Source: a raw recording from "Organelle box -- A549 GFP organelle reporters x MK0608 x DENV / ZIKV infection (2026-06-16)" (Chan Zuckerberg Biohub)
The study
Live A549 human lung adenocarcinoma cells carry one GFP organelle marker and one mCherry virus reporter. Wells combine MK-0608, which blocks viral genome replication, or its solvent DMSO with no infection or the virus matching the reporter (dengue here).

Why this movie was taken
It is one field of uninfected well B3 with 30 uM MK-0608, a drug-only control in a collection comparing drug and infection. Top left: GFP-tagged G3BP1, a stress granule marker. Top right: label-free phase, one plane. Bottom left: mCherry pAL40, a dengue infection sensor; from general knowledge, such sensors sit at the endoplasmic reticulum and enter the nucleus once cut by the viral protease. Bottom right: merge, GFP green, mCherry magenta. Four frames, 0, 6, 12 and 18 h after the first; 0.353 µm per pixel. Spinning-disk confocal; GFP is a maximum projection that may miss part of the cells' depth. Gamma 0.7, fixed contrast; bright parts can saturate. Bleaching, drift and focus are uncorrected. Cells can move, divide or detach unseen between frames. Fields of one well may overlap and are not independent replicates.

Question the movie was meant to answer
How do G3BP1 distribution, sensor signal and the cells themselves look over 18 h with the drug and no virus?

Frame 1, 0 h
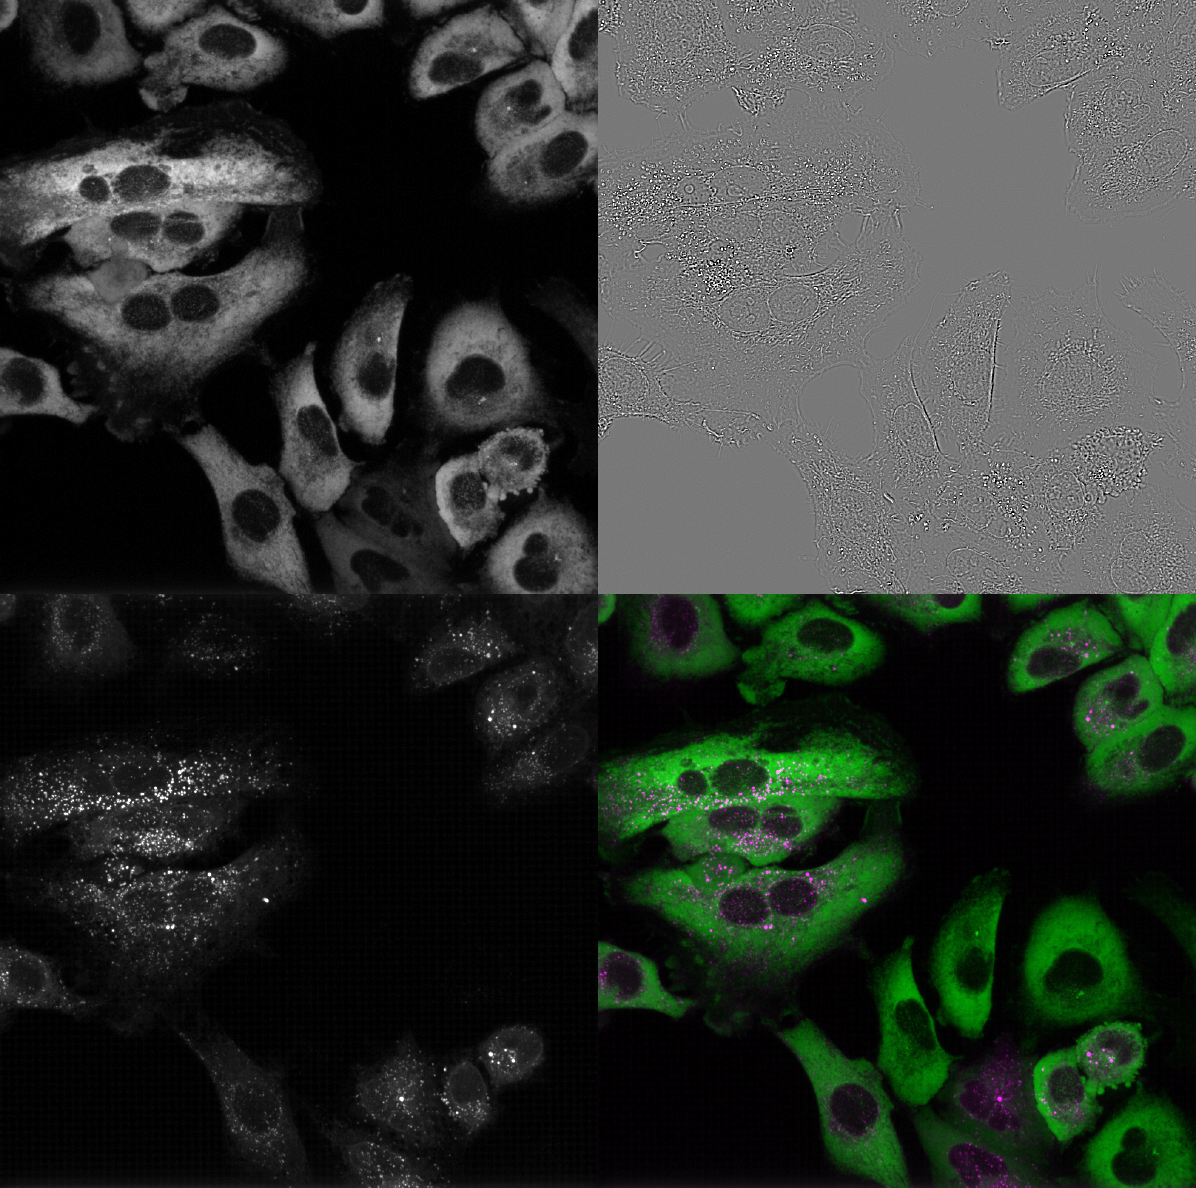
These A549 lung epithelial cells carry GFP-G3BP1, an RNA-binding protein that is normally spread through the cytosol. When translation initiation stalls, it condenses with untranslated mRNA into stress granules. The mCherry dengue sensor should stay outside the nucleus unless viral protease cuts it. MK-0608 is a nucleoside analogue aimed at the viral polymerase, so with no virus this well asks whether the drug alone stresses cells or triggers the sensor.

The cells are not in a general stress response: G3BP1 fills the cytoplasm almost evenly and is largely excluded from nuclei. A few cells hold one or two small bright foci, some beside the nucleus, too few to be a typical stress granule response.

The sensor shows no nuclear accumulation, as most nuclei are darker than their cytoplasm and the few that match it, in thin cells, are no brighter than the rest. Its level varies widely, and the three central G3BP1-positive cells show almost none. It is brightest in puncta, probably sensor clustered or held in lysosomes, where mCherry keeps its fluorescence (PMC3931630), though autofluorescence could contribute; a fainter haze with nuclear rims fits an ER pool.

The sparse cells are mostly spread and attached. Several large ones have two nuclei or lobed nuclei, suggesting earlier failed divisions. One small rounded cell has a knobbly, blebbing edge, and a compact G3BP1-filled body with no visible nucleus, about 19 µm wide, is wedged between two binucleate cells, perhaps a shrinking or loosely attached cell. Because the time since drug addition is not given, these features cannot be assigned to MK-0608.

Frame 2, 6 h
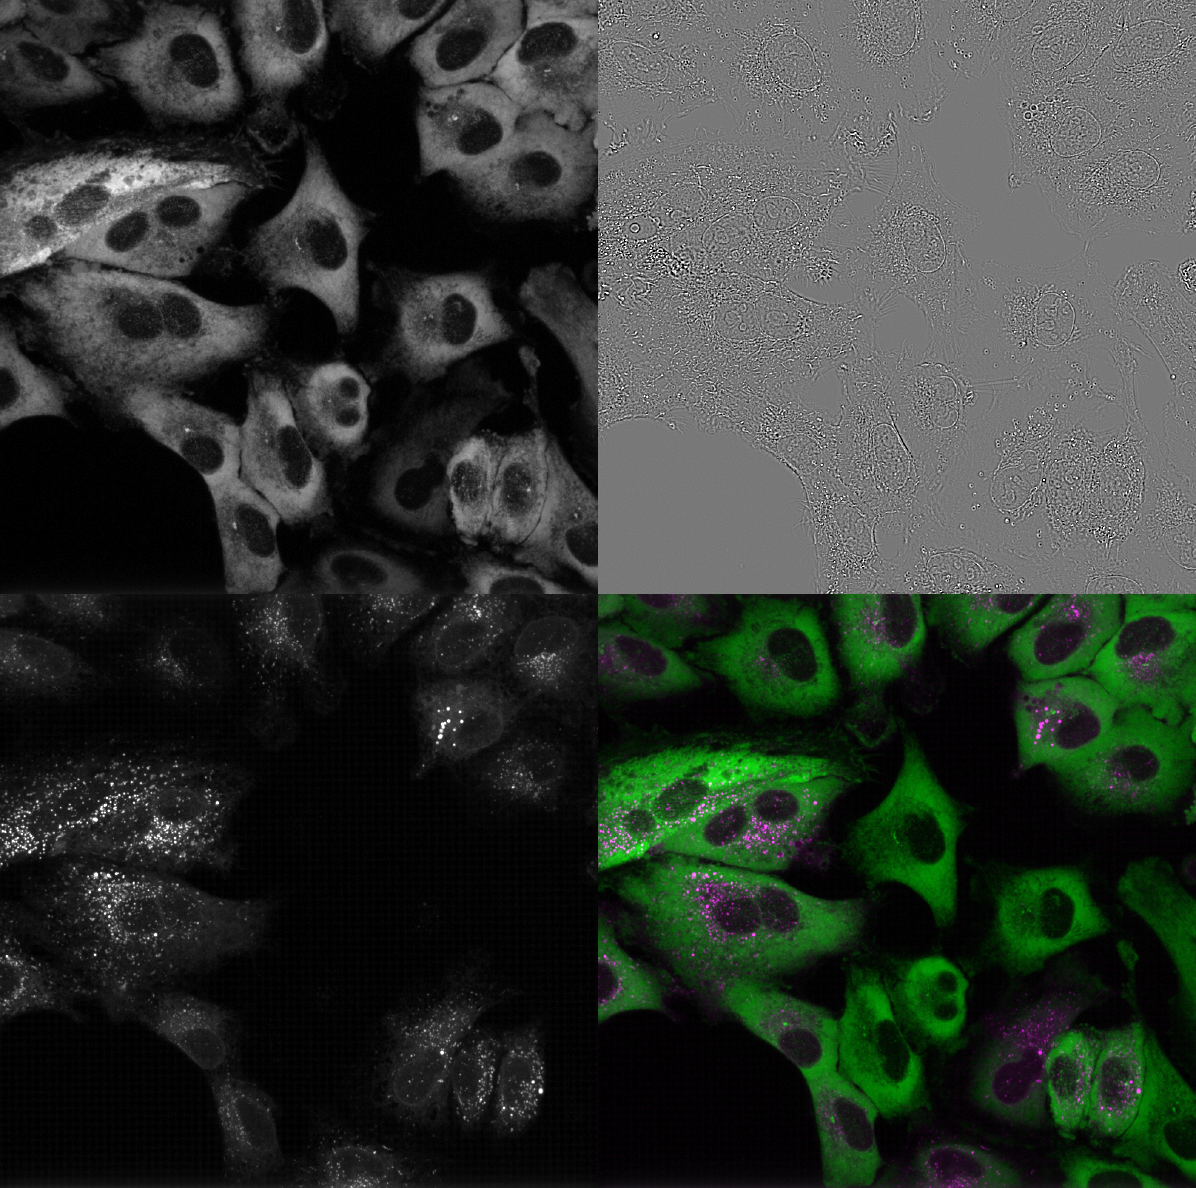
The cells are behaving like motile, attached epithelial cells rather than cells failing under the drug: over 6 h they spread, retract and change neighbours. The large G3BP1-brightest cell draws back toward the field edge, its nucleus moving about 20 µm, while sensor-poor cells occupy space that was empty. Migration probably accounts for most of this, but there are now four central sensor-poor cells instead of three. One of them is compact with two small nuclei, as after a recent division or failed cytokinesis, though a two-lobed nucleus would look similar.

The blebbing cell noted earlier was probably not dying: a spread, smoother-edged pair with similar sensor puncta now sits where it and its neighbour were, most simply the same two cells. The compact body between the binucleate cells did not persist. Only small fragments and granular material lie near its site, so it probably broke up or detached.

G3BP1 stays diffuse, with only isolated foci, mostly beside nuclei, so translation shows no sign of a broad stress-induced arrest.

The sensor still does not accumulate in nuclei: a few thin cells have nuclei as bright as, or slightly brighter than, their cytoplasm, but the nuclear level has not risen. One cell holds fewer, larger puncta; its G3BP1-free vacuoles lie apart from them, so the lysosomal interpretation remains open. The large binucleate cells keep both nuclei, so that state is stable here, but its cause remains unknown.

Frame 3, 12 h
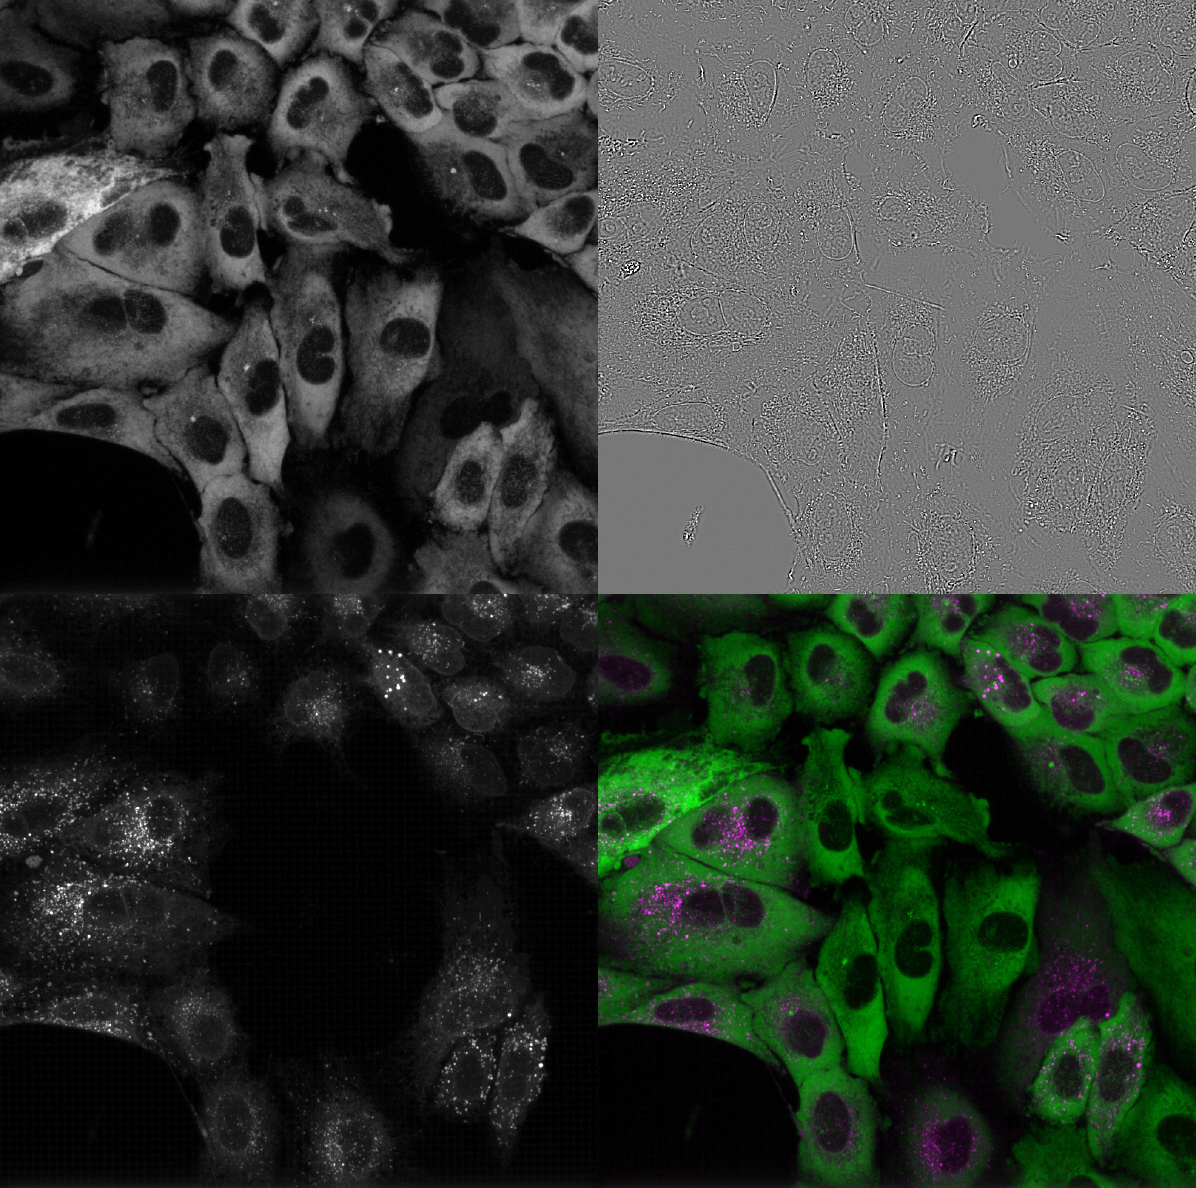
The cells keep closing the gaps between them, with no sign of drug-induced collapse. In the centre, five sensor-poor cells are now present, three of them elongated and lined up side by side, while near the top smaller cells now pack into continuous contact. Migration from outside the field probably contributes, as may division, but no mitotic figure was caught. The large cell-free patch persists, bordered by a smooth inward-curving edge that has advanced only about 5 µm; cells there may be held by contractile tension or a poorly adhesive surface.

G3BP1 remains diffuse, with only single or few foci in some cells, so no broad stress granule response is developing. The brightest cell keeps the coarse, vesicle-pocked texture it already had at 6 h, probably cytosol squeezed between vesicles rather than granules.

The sensor is not being activated, although it is not strictly dark in every nucleus: in several of the packed upper cells the nucleus matches or exceeds the diffuse cytoplasmic signal, in one by nearly twofold. Typical nuclear brightness is unchanged since 0 h, and uninfected DMSO cells of this collection show the same range, so this is probably baseline or overlying ER. G3BP1-poor cells look sensor-rich in the merge mainly because they contribute little GFP. Puncta in the upper binucleate cell have gathered between its nuclei, as lysosomes can.

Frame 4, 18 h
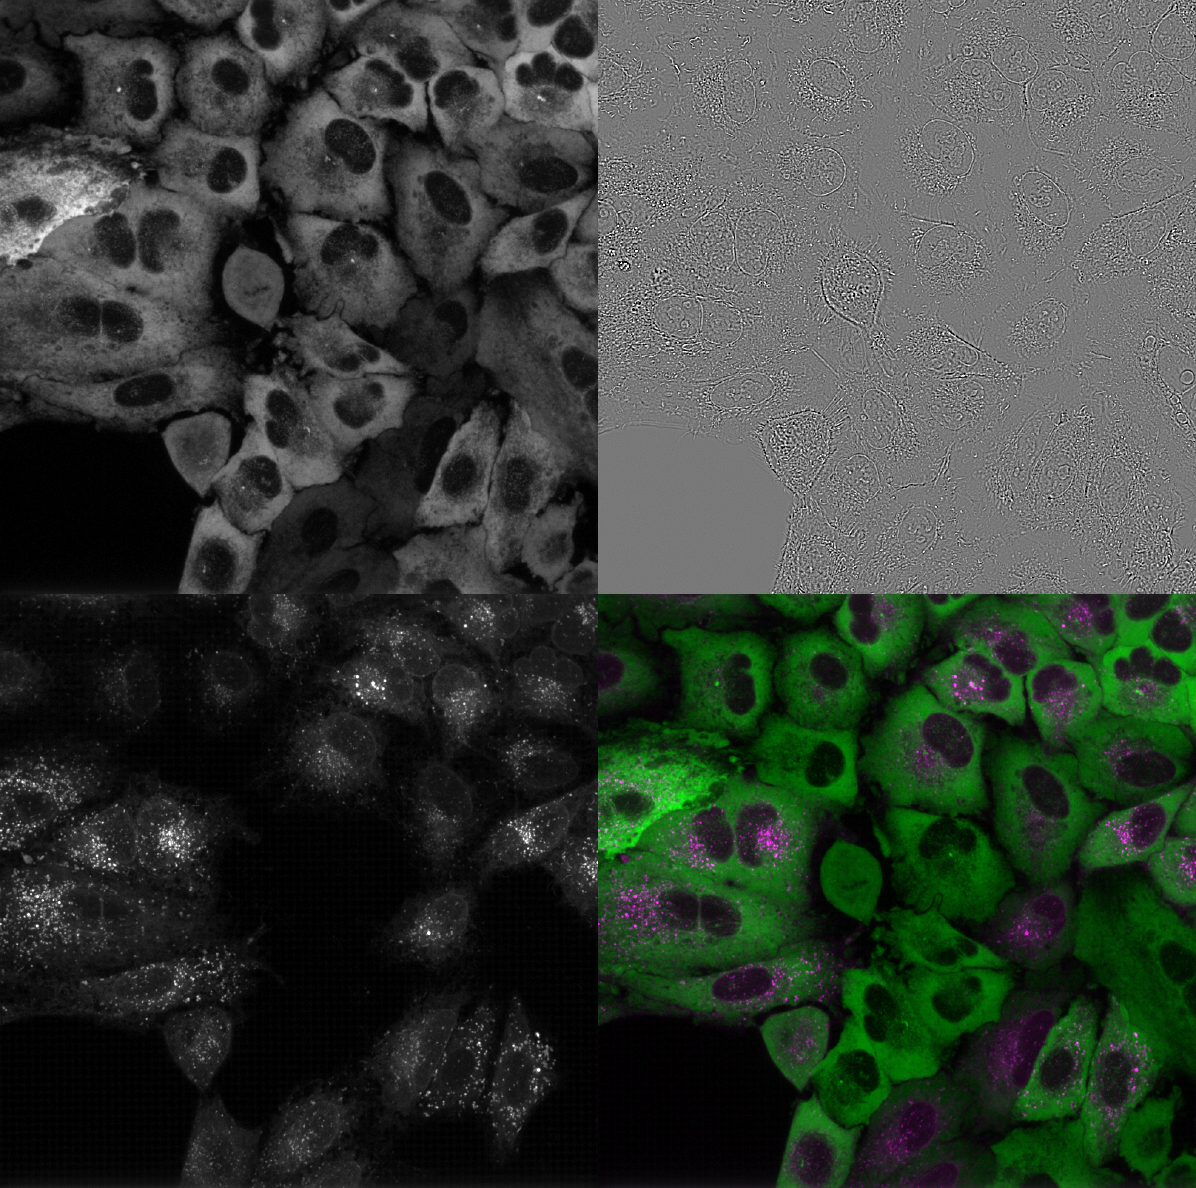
At least one cell is now dividing, so the drug has not stopped the cell cycle throughout this field. In the centre, a sensor-poor cell has rounded up and lost its G3BP1-excluding nucleus. G3BP1 fills it except for a thin dark bar about 10 µm long, probably chromosomes aligned at metaphase after nuclear envelope breakdown. A second compact cell beside the empty patch also lacks a clear nucleus; it may be mitotic, or simply thick enough for cytosol to hide the nucleus in projection. Whether either divides normally is unseen, and lobed or paired nuclei remain common.

Elsewhere, the central sensor-poor cells have rearranged and now number seven instead of five, so division probably contributed, though arrivals cannot be excluded. The upper gap has filled, while the large patch persists.

G3BP1 stays diffuse apart from isolated foci near nuclei, so no broad stress granule response appears at any of the four time points. The sensor shows no clear nuclear accumulation, as expected without viral protease. In the upper binucleate cell the two nuclei have come together, and the puncta that lay between them now form a cluster on the outer side of each, consistent with mobile vesicles displaced as the nuclei closed. This field alone leaves subtler drug effects open.

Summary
A549 cells normally keep G3BP1 dispersed in the cytosol; when translation stalls, it helps condense untranslated mRNA into stress granules. The sensor should reach the nucleus only after viral protease cuts it. At 0 h the cells were sparse, with diffuse G3BP1 and mostly punctate sensor outside nuclei; several large cells were already binucleate. By 6 h cells had moved and respread, and sensor-poor cells occupied former gaps. The blebbing cell and its neighbour had probably become a spread pair, whereas a compact body without a visible nucleus had gone, probably broken up or detached. By 12 h central cells had aligned and upper cells had packed together. At 18 h the field was more crowded, one central cell was probably in metaphase, and the upper binucleate cell's nuclei had closed together, with sensor puncta now outside them. G3BP1 stayed diffuse apart from isolated foci. One cell-free patch persisted behind a smooth edge. Migration probably drove much of the filling; central sensor-poor cells rose from three to seven, so division probably contributed, with unseen arrivals possible.

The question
The movie answers this partly. All four frames show diffuse G3BP1 with only sparse foci, and sensor in puncta with faint nuclear rims. Some nuclei match or modestly exceed their cytoplasm in sensor, but typical nuclear brightness stays flat over 18 h. Cells stay largely attached and motile, gaps fill, and the probable metaphase argues against a complete cell-cycle block. There is thus no sign of a broad stress granule response, sensor activation or widespread death. The readouts can respond: in a dengue-infected DMSO field of this collection, sensor filled most nuclei by 12 h, about four times brighter than here, and some cells held many G3BP1 granules by 18 h. Two uninfected DMSO fields show lobed nuclei, single foci, sensor puncta and metaphase cells like those here, so none of these needs the drug. Brief granule episodes could fall between frames, and sensor-poor cells say little about activation. The time of drug addition is unknown and few fields were compared, so a modest drug effect on nuclear shape or growth is not excluded.

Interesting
First, lobed, paired or clustered nuclei recur, including a many-lobed nuclear cluster in one upper cell at 18 h. They could reflect failed cytokinesis or faulty segregation; the shapes are clear, the cause is not, and similar nuclei without drug point to the cell line or its culture. Imaging DNA every few minutes in drug and DMSO wells would catch the divisions and show whether the drug changes their failure rate.

Second, several cells carry one G3BP1 focus beside or between nuclei. It could be a small stress granule, a protein aggregate or material near the centrosome. I am confident the foci exist, also without drug, but not what they are. Staining for poly(A) RNA, another granule protein and pericentrin, plus cycloheximide, which dissolves typical stress granules, would separate these.

Third, sensor level varies independently of G3BP1, and the central cells have no sensor above background. Silencing or a mixed founding population could explain this, moderately likely. Sorting and regrowing sensor-poor and sensor-rich cells, then infecting them, would test whether the difference is heritable and leaves infection undetected.

